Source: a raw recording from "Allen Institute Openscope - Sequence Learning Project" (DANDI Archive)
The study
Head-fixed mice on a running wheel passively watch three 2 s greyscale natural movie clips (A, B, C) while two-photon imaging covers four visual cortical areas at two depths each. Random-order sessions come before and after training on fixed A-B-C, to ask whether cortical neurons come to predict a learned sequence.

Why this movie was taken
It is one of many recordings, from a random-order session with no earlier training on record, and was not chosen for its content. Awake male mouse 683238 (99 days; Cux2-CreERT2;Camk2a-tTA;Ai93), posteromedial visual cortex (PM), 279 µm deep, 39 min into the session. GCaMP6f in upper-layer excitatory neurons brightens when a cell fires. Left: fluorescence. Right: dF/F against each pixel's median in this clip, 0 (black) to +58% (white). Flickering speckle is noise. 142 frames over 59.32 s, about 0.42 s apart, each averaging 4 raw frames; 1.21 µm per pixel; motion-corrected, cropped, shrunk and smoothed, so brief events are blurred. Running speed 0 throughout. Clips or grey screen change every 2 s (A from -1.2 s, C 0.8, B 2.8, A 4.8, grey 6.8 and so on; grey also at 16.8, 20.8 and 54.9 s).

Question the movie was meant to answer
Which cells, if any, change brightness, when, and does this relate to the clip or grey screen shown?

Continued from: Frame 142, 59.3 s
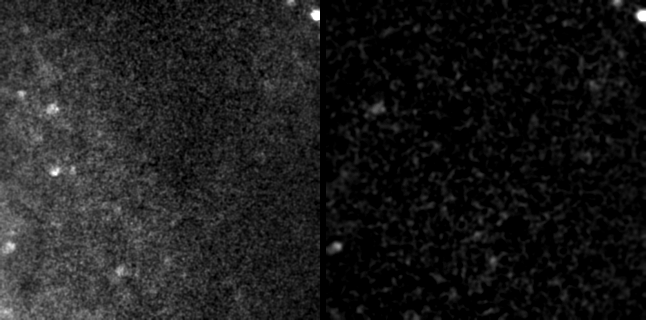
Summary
Layer 2/3 excitatory neurons in PM integrate V1, thalamic and recurrent input, while inhibition keeps their firing sparse. Spikes admit calcium, GCaMP6f brightens, and the signal decays as calcium is cleared. In this mouse line most isolated single spikes go undetected under typical population imaging [PMC8060029], so the events seen are mainly bursts and a dark cell need not be silent. Here the active set kept turning over, a few cells at a time, in a still mouse, with the largest joint activation in B at 15.6 s. Several cells recurred: the tapered cell fired at 0.0, 3.8-5.9, 24.8 and 27.3 s, in more than one clip, and a round soma rose at 0.8, 6.7 and 10.9 s, each about 2 s after A began. One member of a side-by-side pair fired repeatedly in C, strongly at 1.7, 24.0 and 32.0 s, while its partner never exceeded about 7% dF/F. Grey sometimes left PM almost silent, yet strong signals also appeared in grey at 7.2, 18.1 and 55.5 s.

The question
Partly, and for one cell clearly. The responsive pair member rose in seven of ten C presentations (from 0.8, 10.8, 22.8, 30.8, 34.8, 40.9 and 46.9 s), usually 0.6-1.8 s in, and rebounded in an eighth (24.8 s); it failed in the last two. No rise began in A, B or grey; signal there was the tail of a C response. Shuffling the clip labels matches this in about 1 of 20,000 tries, which survives correction for the cells and clips compared, although the time window was chosen after seeing the data. Weaker candidates are an edge cell late in four A presentations, a mid-field cell 1.2-1.4 s into three, and a soma with strong bursts in B at 19.4 and 50.5 s. Most other cells show no secure link. Grey neither silences PM nor reliably recruits cells. Prediction of upcoming clips cannot be judged from so few repeats, and running cannot explain the changes.

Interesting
1. The C-selective cell keeps its clip but not its strength: it saturates in some C presentations, reaches 15-40% in others and ends silent. V1 neurons also answer natural movies in sparse episodes with stable timing and unstable gain, across weeks [PMC8397750]; adaptation or arousal could act here within seconds. The selectivity is well supported, the cause unknown. More C repeats with pupil size would test it.

2. The side-by-side pair differs sharply: one fires in bursts, the other stays visible but unresponsive. This could mean different inputs despite close spacing, or a partner with high indicator content and poor calcium signalling. The difference is clear; its cause is uncertain. Comparing both cells across other stimuli, with a check for nucleus-filled indicator, would test this.

3. A dendrite-like process lights up at 7.2, 10.9, 24.0 and 58.1 s, late in A or in mid-C, and a compact glow at its base twice outlasts it (11.8 and 24.4 s). Thin dendrites may clear calcium faster than the soma. Confidence is low to moderate: surrounding tissue shows no sideways shift at these times, but axial movement could still mimic this. Faster multi-plane imaging with a structural label would separate them.

